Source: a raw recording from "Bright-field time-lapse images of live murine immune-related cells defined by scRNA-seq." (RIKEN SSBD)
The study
The depositors filmed single live mouse cells in bright field (Nikon Ti2-E, 20x objective), then isolated each with an automated cell picker and assigned its type by single-cell RNA sequencing. One set covers three cell lines; the other covers primary peripheral blood mononuclear cells (CD4+ T, CD8+ T and B cells).

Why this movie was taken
It is one of many recordings pairing a cell's appearance with its sequenced type; it was not chosen for any event and may be uneventful. It shows one primary CD4+ T cell. No treatment, stimulus or control is recorded; medium, temperature and substrate are unknown. There is no fluorescent marker: grey levels are optical contrast and depend on focus. There is a single panel and one focal plane, with 30 frames 1 min apart (0 to 29 min). The field is 32 x 32 µm, enlarged 4x (bicubic) from 100 x 100 pixels, so fine detail is limited (0.08 µm per pixel as shown). Contrast is fixed; no frames were dropped or averaged. The crop appears re-centred on the cell in each frame (inferred), so travel across the dish cannot be read.

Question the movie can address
What do the cell's outline, size and internal contrast look like over 29 minutes, and do they change?

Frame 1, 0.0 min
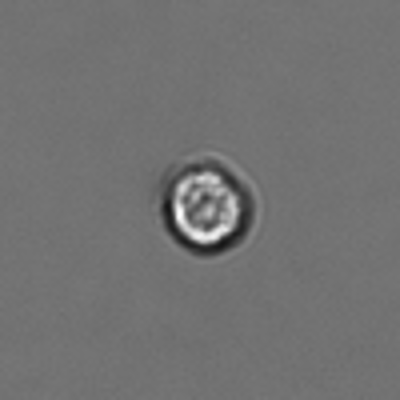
This is a single mouse CD4+ T cell from blood, a helper lymphocyte that in the body circulates and crawls through lymphoid tissue, scanning other cells for peptide on MHC class II. In resting T cells generally, a nucleus of mostly condensed chromatin fills nearly the whole cell, leaving a thin shell of cytoplasm with a few mitochondria. Beneath the membrane, cortical actin and myosin, tied to it by ERM proteins, hold the cell round. Chemokine, adhesion or receptor signals can loosen that cortex locally, so the cell polarises with a leading edge and a trailing uropod. No stimulus is recorded here, so the movie asks how far the cell holds or changes its shape unprompted over 29 minutes.

At the start the cell is compact and nearly round, roughly 7–7.5 µm across, the size expected of a resting lymphocyte rather than an enlarged, activated blast. It has no clear lamellipodium or uropod, but its outline is slightly angular, with a low shoulder on one side and, on another, a soft, smudged margin well under 1 µm wide, which might be a thin membrane sheet, a shallow bulge of the cortex or a tilt in the cell. The mottled interior probably reflects clumped chromatin with organelles above or below it; the bright and dark rims are mostly refraction and cannot be read as membrane or cytoplasm. The intact, refractile outline suggests a live cell.

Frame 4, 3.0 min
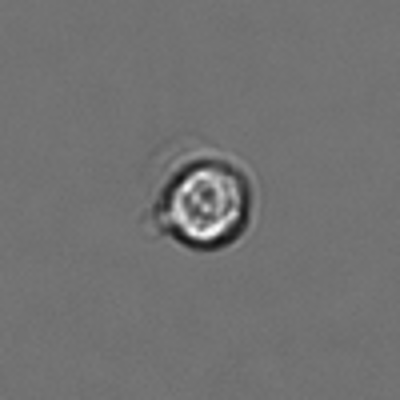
The T cell has broken its round symmetry: within the last minute it pushed out a small knob, about 1–2 µm long, from one flank, where the outline had been smooth. Its cortex has probably weakened or been remodelled at that spot. Myosin-driven pressure could then force out a bleb, or Arp2/3-driven actin could push out a small pseudopod; either can form within a minute, and frames a minute apart cannot separate them. A small uropod or an attached vesicle is also possible.

The adjoining flank was not quiet before this. At 1 minute its soft margin carried a thin, doubled fringe, still faintly there at 2 minutes, and a faint arc now lies farther out from the same flank, perhaps a thin sheet of membrane spreading out of focus, perhaps only an optical fringe. The cell body keeps roughly its size and a sharp refractile edge, so nothing suggests swelling or lysis. The body became slightly angular at 1 minute and rounded by 2, so the knob arose from a smooth contour. The changing interior mottling could reflect rotation, organelle movement or focus.

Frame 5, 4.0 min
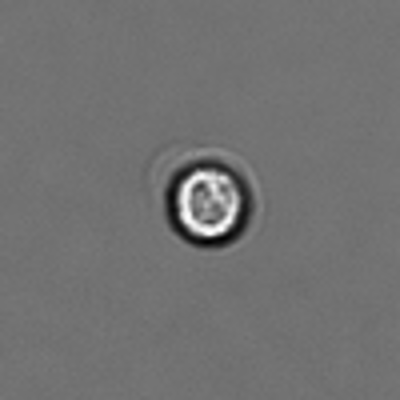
The T cell has lost its knob within a minute and is nearly round again, so the protrusion was probably brief and its cortex has regained control of the flank. In blebs of other cells, actin reassembles under the bare membrane, ERM proteins re-tether it and myosin II pulls it back in about a minute or two. A small pseudopod can also collapse this quickly once Arp2/3-driven growth stops, so the timing does not decide between them. A stable uropod now looks less likely, but a vesicle could have detached, or the knob could have turned above or below the cell body.

The faint arc persists and is clearer along one flank, bowing out beyond the cell's ordinary diffraction fringe. That modestly favours a thin, out-of-focus membrane sheet or bulge, so the cell may not be fully quiet. The body stays about 7 µm wide; its stronger, more even rim fits rounding up but could equally be a focus shift.

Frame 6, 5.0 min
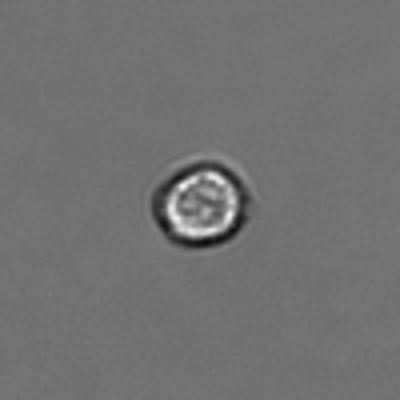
The T cell has lost its roundness again, and this time the whole body is involved: it has widened from about 7 to 8 µm along one axis and become angular, while staying about 7 µm across the other. One flank now bulges as a blunt wedge with a paler rim, close to where the faint arc lay, and the arc itself is gone. A thin sheet may have been drawn in or filled by the body, though a protrusion tipping into focus would look similar.

The opposite flank has a small gap in its rim between two short points, perhaps the base of another thin protrusion or a ruffle. Changes on opposite sides suggest cortical actin and myosin are being remodelled at several sites, without a settled front and uropod. The thinner bright rim and broader interior could mean slight flattening, but a focus shift would do the same, so a wider outline is not evidence of growth.

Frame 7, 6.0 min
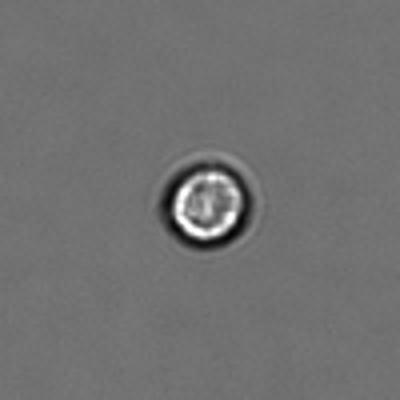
The T cell has pulled itself nearly round again within a minute, its second brief departure and recovery in four minutes. It has narrowed from about 7.9 to 7.6 µm along its long axis, while the other axis stays near 7 µm. The blunt wedge has shrunk to a low point on the same flank, and the gap between the two short points opposite has closed.

Cortical tension from actin and myosin II has probably drawn both sides in, and the remaining point may be the last of the wedge, so the recovery is not quite complete. The cell seems to be testing its shape without keeping a front or uropod, though a turn of the cell could hide a protrusion.

The brighter, thicker rim fits a rounder, taller cell bending light more strongly, but refocusing would do the same. The ordinary fringe around the cell is again the only one; the arc that stood outside it at 3 and 4 minutes has not returned, which fits a thin sheet withdrawn or turned out of view. The rearranged mottling cannot be assigned to particular organelles.

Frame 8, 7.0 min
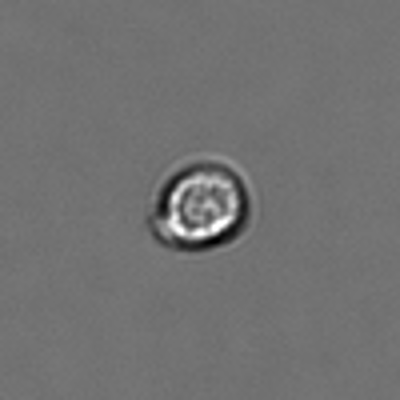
The T cell has broken its roundness a third time. Within a minute it has pushed a broad, blunt cap from one flank, about 3 µm wide and 1–1.5 µm beyond the body, beside the low point left by the last wedge. The cap is pale and mostly featureless inside a thin, curved edge, and the body's bright inner rim still runs behind it, so mainly clear cytoplasm seems to have moved out while the nucleus stayed behind.

A smooth, clear cap modestly favours a bleb, with membrane lifted off the actin cortex by myosin-driven pressure. A thin Arp2/3-driven lamellipodium seen partly out of focus could look similar.

The knob at 3 minutes, the wedge at 5 and this cap have all come from the same side of the cell. The cortex there may stay weak, or a front may be starting to form, though cell rotation makes sites hard to match. The adjoining flank has straightened, perhaps through uneven cortical tension. The rest of the body keeps its size, so the cell is reshaping locally, without general swelling.

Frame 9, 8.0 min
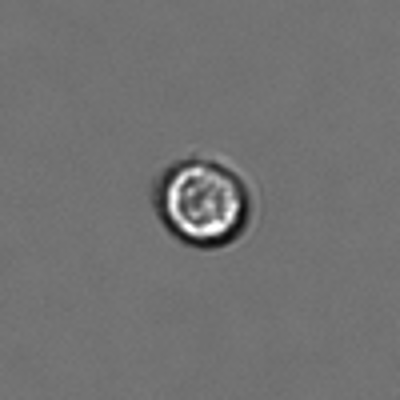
The T cell has taken back its cap within a minute, but it is still a mild oval and not yet round. The flank that carried the cap is now smooth, even slightly flattened, with a continuous dark edge, while the cell measures about 7.8 µm along one axis and 6.9 µm across. Cortical actin probably rebuilt beneath the lifted membrane and myosin II drew it in. That speed fits a small bleb, but a collapsing pseudopod remains possible.

Most of the extra length comes from the neighbouring flank, which has a soft, smudged edge, and a tiny faint point stands off another side. These could be thin membrane folds or a new low bulge, or the cap turned out of focus by rotation, which the rearranged mottling would allow.

The knob, the wedge and the cap were each lost or reduced to a remnant by the next frame, so the cell seems able to reshape but not to stabilise a front. With one frame a minute, this alternation cannot be taken as a true rhythm.

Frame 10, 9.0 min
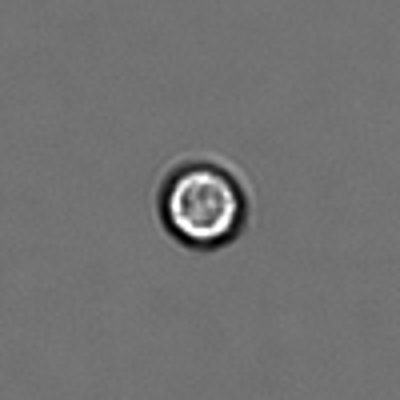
The T cell has now finished rounding up. The soft edge and the faint point left at 8 minutes are gone, and the outline is almost circular, about 7.1–7.3 µm on both main axes, where a minute ago it was still a mild oval. The cortex has probably become continuous again, with actin and myosin II spreading tension evenly and any remaining membrane folds drawn in. Those leftovers were therefore short-lived, or have turned out of view; they were not the start of a lasting front.

This recovery took two frames, one to lose the cap and one to lose the soft margin beside it, so different parts of the cell edge seem to be retaken separately. A protrusion that came and went between frames would be missed.

The thicker bright rim, smaller interior and more complete outer fringe fit a rounder, taller cell, but a focus change could explain all three, so they do not show the nucleus or cell shrinking. The sharp edge and steady width still give no sign of swelling or lysis.

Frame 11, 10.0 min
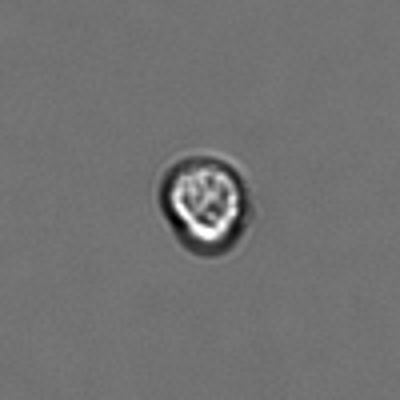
The T cell has left its round state within a minute and broken its roundness again, now by drawing its whole body into a blunt pear shape. It has lengthened from about 7.2 to 8 µm on one axis while staying about 7 µm across the other. A broad lobe forms the narrow end, with a slight indentation on one side of its base.

The lobe's margin is wide and pale, so it is probably thin, mostly clear cytoplasm. Unlike at 7 minutes, the bright inner rim also tapers toward the lobe, which suggests that the deeper contents, perhaps the nucleus, are being shifted or squeezed that way. A locally weak cortex yielding to myosin-driven pressure could do this, as could actin-driven polarisation, but one frame cannot show a front or direction of travel.

The lobe lies away from the side that carried the knob, wedge and cap, so either a new site has weakened or the cell has turned. A faint point, about 1 µm long, has also appeared on the adjoining flank, perhaps a small membrane fold, so remodelling again involves more than one site. The thinner rim and clearer mottling could mean slight flattening or refocusing, and do not show growth.

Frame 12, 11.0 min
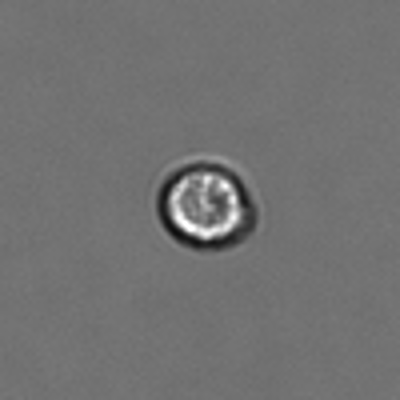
The T cell has drawn in its broad lobe but has not become round this time, because a new blunt bulge stands on the adjoining flank. The body has shortened from about 8 to 7.1 µm along the old pear axis, and its inner rim is nearly circular again, apart from a slight point facing the lost lobe. The deeper contents have therefore probably relaxed from their taper as myosin II and rebuilt cortical actin pulled the lobe in.

The bulge is about 2.5 µm wide and 0.7–1 µm high, pale, with a sharp notch at one edge. It sits close to the faint point seen at 10 minutes, so that point may have been an early protrusion and not a membrane fold. With the inner rim unbroken behind it, it probably holds mostly clear cytoplasm, which again fits a bleb or a small pseudopod.

Pressure released by the retracting lobe could have helped fill it. The lobe could instead have travelled around the cortex, or the cell could have turned.

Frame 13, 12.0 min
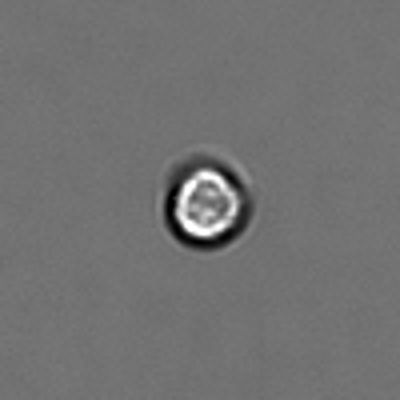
The T cell has mostly drawn in its bulge but has again failed to round up, because a new cap stands well away from it, beyond the next flank. The old bulge is reduced to a soft, greyish edge, narrowing the cell there from about 8 to 7.1 µm, while the cap lengthens the other axis from about 7.1 to 7.7 µm.

The cap is broad, low and pale, about 3 µm wide, and the bright inner rim runs unbroken behind it, so clear cytoplasm probably moved out without the nucleus. Cortical tension retaken at one site could push fluid out at another weak spot.

The lobe, bulge and cap lie in turn around the cell. In some other cells a bleb travels round the cortex this way, but separate protrusions or rotation would look the same at one frame a minute. Either way, no lasting front has formed. The brighter rim and smaller interior suggest a taller cell or refocusing.

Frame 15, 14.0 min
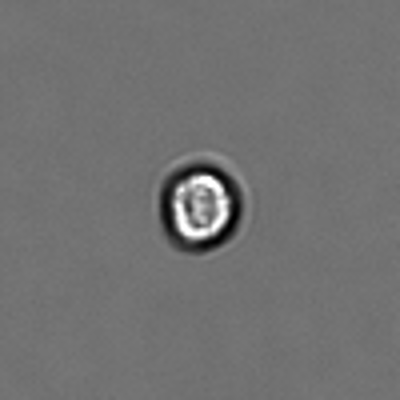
The T cell first retook its cap and became nearly round, about 7.2–7.4 µm both ways at 13 minutes, then became oval within the next minute. The old bulge's soft edge went with the cap, so cortical actin and myosin II probably regained both sites. This pause ends the possible circling sequence, giving no support for a bleb that keeps travelling round the cortex.

The new oval comes mainly from narrowing: the cell is now about 6.6 µm across, while its long axis is about 7.4 µm. The bright inner rim narrows with the outline, so the whole body, perhaps including the nucleus, is involved, unlike the clear caps. Myosin II may be squeezing the flanks and making the cell taller, or a slightly flattened cell may have rolled to show a narrower face.

One end has a soft, greyish margin, perhaps a low bulge opening where the cortex is weaker. It is too slight to call a front, and the narrower outline does not establish a loss of volume.

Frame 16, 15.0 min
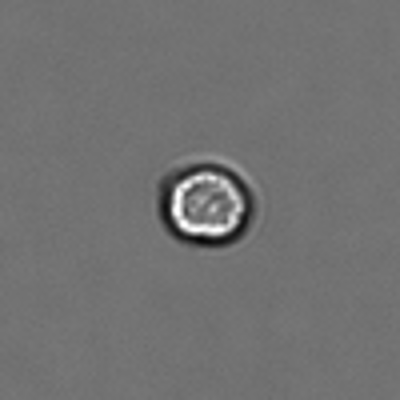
The T cell has reversed last minute's narrowing and now lies oval the other way. It has widened from about 6.6 to 7.5 µm across its narrow axis and shortened from about 7.4 to 6.8 µm along the former long one. The sides have probably yielded as cortical myosin II tension eased there, while the soft-edged end was drawn in; a rolling, slightly flattened cell could swap its axes just as well. Recovery within a minute argues against the narrowing having been a loss of volume.

The soft margin did not grow into a front. A small, smudged shoulder, well under 1 µm high, now stands on another flank, perhaps a low bleb or membrane fold, and a shallow dent marks the side near the lost soft end, perhaps where the cortex is still pulling inward.

The inner rim has widened more than the outline, with thinner brightness and clearer mottling, which fits a lower, flatter cell or refocusing and does not show nuclear growth.

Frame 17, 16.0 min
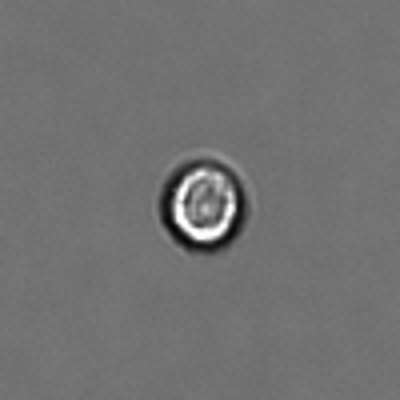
The T cell has reversed its oval again, returning to nearly the proportions it had at 14 minutes: it has narrowed from about 7.5 to 6.9 µm on one axis and lengthened from about 6.8 to 7.5 µm on the other. The bright inner rim has reshaped with the outline, so the whole body is involved, probably through myosin II tightening the flanks while the ends yield.

Because the two axes have almost exchanged lengths, a fixed oval that turned is a serious alternative. Turning alone does not easily explain why the shoulder has shrunk to a tiny nick and the dented side now bulges outward as a blunt, soft-edged end; the cortex there has probably relaxed and filled out. That end is too low to count as a lasting front.

The nearly unchanged outline area gives no sign of swelling or shrinkage. The rim is uneven, thick at the blunt end and broken near the opposite one, which could reflect tilt or shifted contents.

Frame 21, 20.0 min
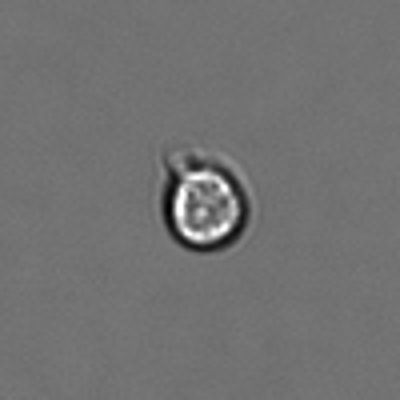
The T cell spent three minutes fairly close to round, then pushed out its most ragged protrusion so far. By 17 minutes its oval had relaxed to about 7 by 7.5 µm and the blunt, soft-edged end had been drawn in, so that end did not become a front, though two flanks kept soft, low margins. The body was slightly angular at 18 minutes and mildly oval at 19, when a small step marked one flank. From near that step, within the last minute, it extended a process about 3 µm wide and 1.5–2 µm long.

Two darker edges, one tapering to a point, enclose a paler middle with a faint outer margin. This is less like the smooth 7-minute cap and modestly favours a thin, Arp2/3-driven ruffle or pseudopod; a crumpled, retracting bleb or an attached vesicle could look similar. The inner rim keeps its curve behind the process but dims at its base, so the nucleus probably stayed in the body, while some cytoplasm may open into the process there. The body remains about 7 µm across, so this is local remodelling, not swelling; whether the process lasts will test whether the cell can hold a front.

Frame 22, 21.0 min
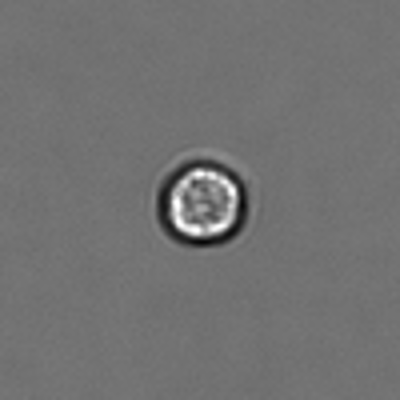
The T cell has withdrawn its ragged process within a minute, so even the most elaborate protrusion so far did not become a lasting front. The flank that carried it now has a continuous edge, only slightly flattened, and the cell is nearly round at about 7.1–7.3 µm both ways. Cortical actin has probably closed over the site while myosin II drew the membrane in, leaving no stub or fold in view.

So quick and complete a loss fits a ruffle or pseudopod whose Arp2/3-built actin was rapidly taken apart, or a bleb already crumpling as it retracted at 20 minutes; the modest case for a pseudopod is therefore no stronger. An attached vesicle could have detached, although no free fragment is visible nearby, or the process could have turned above or below the body.

A faint, broad fringe remains outside that flank, but it resembles the ordinary halo and is weak evidence for a thin sheet. The steady body width again argues against swelling or lysis.

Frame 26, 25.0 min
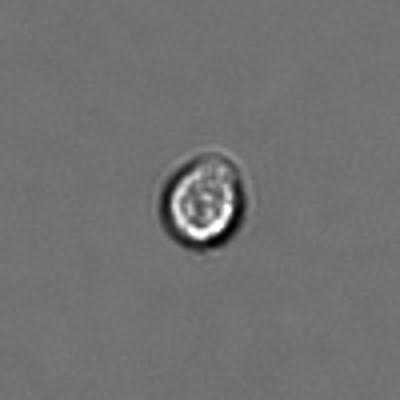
The T cell has left its round state for four minutes and is now an egg shape about 8 µm long and 6.8 µm across, with a protruding end that has lasted two successive frames. A low, soft bulge opened on one flank at 22 minutes. By 23 minutes the cell was angular, with a thin grey margin along the opposite side, probably a membrane sheet or low bleb. At 24 minutes one end was drawn into a blunt point beside a soft-edged flank bulge. Within the last minute that bulge was withdrawn while the point broadened into a rounded lobe.

Several competing weak sites may thus have given way to one, as actin growth or myosin-driven flow favoured that end. The lobe is mottled, unlike the clear caps, so organelles or part of the nucleus have perhaps moved into it, though refocusing could add texture. A tiny point opposite might be a membrane fold or an early rear, but is too slight to call a uropod. Two frames are not yet a stable front, and rotation could have altered the view.

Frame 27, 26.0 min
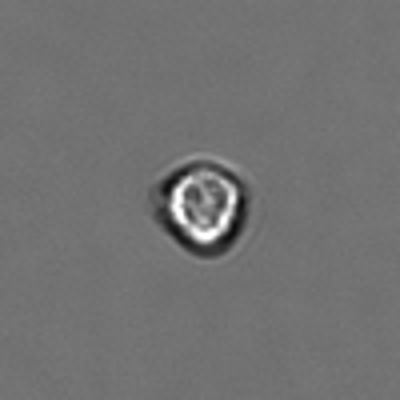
The T cell has drawn in the lobe that lasted through 24 and 25 minutes, so it has again failed to keep a front. That end is now broad, with a continuous dark edge, though its bright inner rim is only partly restored and still dim; most of whatever gave the lobe its mottling has probably slipped back into the body.

The cell remains about 7.8 µm long because the opposite end has filled out into a blunt, grey-edged taper where the tiny point stood. That makes an early uropod a less likely reading of the point; probably the cortex there weakened while myosin II tightened the old lobe. A flip of the whole egg could look similar, but the new end has an intact inner rim and no mottling.

One flank also carries a faint, pale bulge, well under 1 µm high, between two short dark points, perhaps a thin ruffle or small bleb. With two sites active again, my suggestion at 25 minutes that one had won out looks wrong.

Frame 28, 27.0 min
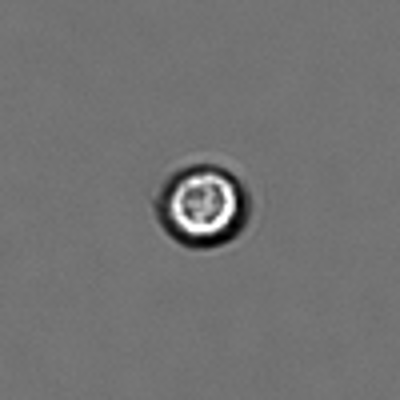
The T cell has pulled itself closer to round within a minute, ending the elongated spell that began at 24 minutes. Its blunt, grey-edged taper has been drawn in, shortening that axis from about 7.8 to 6.8 µm, while the other axis stays near 7.5 µm, so a mild oval remains the other way. The end that filled out at 26 minutes therefore did not become a front either. The inner rim has lost its taper and become a near-circular ring along with the outline, so the whole body, perhaps including the nucleus, has relaxed, probably as actin and myosin II restored more even cortical tension.

The pale flank bulge has closed too, leaving one faint, tapered point well under 1 µm long on the same side. This is probably a membrane fold or the last of a thin ruffle, and its pointed form modestly disfavours a smooth bleb.

The somewhat smaller outline, with its thicker, brighter rim, fits a rounder, taller cell or refocusing; it does not show lost volume.

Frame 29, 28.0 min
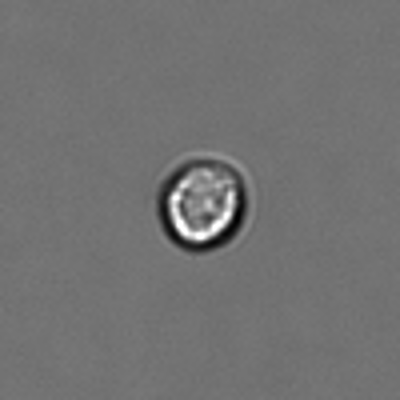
The T cell has changed shape again within a minute, becoming a blunt egg without pushing out a discrete protrusion. The axis that was short has lengthened from about 6.8 to 7.4 µm while the other has shortened from about 7.5 to 7.2 µm. The outline is therefore only gently elongated, and the egg shape shows best in the inner rim, which is now about 6 µm long and 5 µm across, roughly along the axis that was long from 24 to 26 minutes. The cortex may keep yielding more readily along that line, though a rotating cell makes this a weak inference.

The broad end has lost its strong inner rim, and mottled texture now reaches almost to the edge there. Unlike the clear caps, this suggests that organelles or nuclear material lie close to the membrane, perhaps pushed there as myosin II tightens the narrower, still bright-rimmed end. Tilt or uneven flattening could also break the rim on one side.

The tapered point on the flank has gone, so that fold or ruffle was probably drawn in. The wider, more mottled interior fits flattening or refocusing, and does not show nuclear growth.

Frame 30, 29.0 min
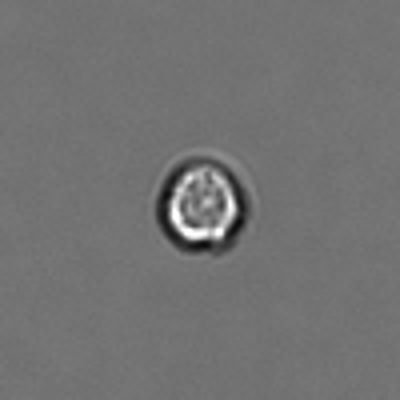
The T cell has opened a new small bulge at the edge of what was its narrow end a minute ago, and it ends the movie still reshaping. The bulge is soft and grey, about 2 µm wide and well under 1 µm high, with a sharp notch at one side and a break in the bright inner rim behind it. The cortex has probably given way there, as a low bleb or the start of a ruffle. If myosin II was tightening that end at 28 minutes, the pressure may have found a weak spot within it.

The opposite, formerly broad end has tapered, and its inner rim has closed in from both sides but still gapes at the tip. Its contents have probably drawn only partly back from the membrane, though tilt remains possible.

Across 29 minutes the cell has stayed about 6.7–8.2 µm wide, apart from its thinnest processes, with a sharp edge and no sustained swelling or lysis. It repeatedly remodelled its cortex, yet no discrete protrusion was followed beyond about two frames, so no stable front or uropod formed.

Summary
A CD4+ T cell holds itself round with a tense cortex of actin and myosin II, and protrudes where that cortex weakens or where Arp2/3-driven actin pushes the membrane out. That mechanism is known from other work; here only shape was seen. The cell began compact and nearly round, with a soft margin on one flank that was followed by a faint arc there until 4 min. A knob at 3 min, a wedge at 5 and a clear cap at 7 all rose from the same side, and the cell was round again only at 9. A lobe, a bulge and another cap followed at successive sites from 10 to 12 min. The cell swapped its oval axes between 14 and 16 min, stayed fairly round at 17–19, and made a ragged process at 20 that was gone at 21. It bulged and turned angular at 22–23, held a lobed end through 24–25, filled out the opposite end at 26, and became a mild oval at 27. It ended gently egg-shaped with a new low bulge at 29. Cortical tension probably reclaimed each site, so no lasting front or uropod formed.

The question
The movie answers this partly. The outline clearly changes, alternating irregularly between near round (4, 9, 18, 21 min) and capped, oval or lobed (7, 8, 10, 15, 20, 25 min), mostly within a minute. The size shows no sustained trend: the body stays about 6.7–8.2 µm wide, and its outline area varies by only a few per cent about 44 µm², although cell height and volume are unknown. The internal contrast also changes, from a thin rim with a broad mottled interior (5, 28 min) to a thick bright rim with a small interior (9, 14, 27 min). The rim is brighter when the outline is smaller, which fits a cell rounding up and growing taller, but focus could do the same. The mottling also rearranges in another CD4+ T cell of the set that stays round throughout, so it does not by itself report reshaping, nuclear growth or organelle movement.

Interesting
1. The cell protrudes repeatedly without a recorded stimulus, yet rarely holds a site beyond a frame. It lies between two other CD4+ T cells of the set: one stayed round without visible protrusions, and one repeatedly elongated, to nearly 12 µm. Handling and imaging therefore do not force one behaviour on every cell, but each cell's own state or surroundings could differ. In other work, human naive CD4+ T cells polarise stably when given CCL21 (PMC10562802), so this cell may be searching for cues without such a signal. I am confident of the shape changes, not of the cause. Faster imaging on ICAM-1 with or without CCL21, plus a viability dye, would test this.

2. Some protrusions are clear with an inner rim behind them (7, 12 min), while the 25-min lobe is mottled. Two processes may be at work: blebs of clear cytoplasm, and whole-body deformation that carries the nucleus. In cytotoxic T cells depleted of Arp3, blebs about 3 µm wide expand in about 19 s and retract in about 32 s, whereas control cells showed none (PMC7028084). A bleb of that kind would fit the one-frame lifetimes here, and many would be missed between frames. My confidence is low to moderate. Membrane, F-actin and DNA labels could separate the two: blebbistatin should suppress blebs, while blocking Arp2/3 with CK-666 should remove pseudopods and might increase blebs.

3. New sites open as others close (11–12, 26 min), perhaps because retraction pressurises weak cortex elsewhere. My confidence is low, since rotation or chance could mimic it. Three-dimensional imaging every few seconds with a myosin reporter, and local laser ablation of the cortex, would test the coupling.

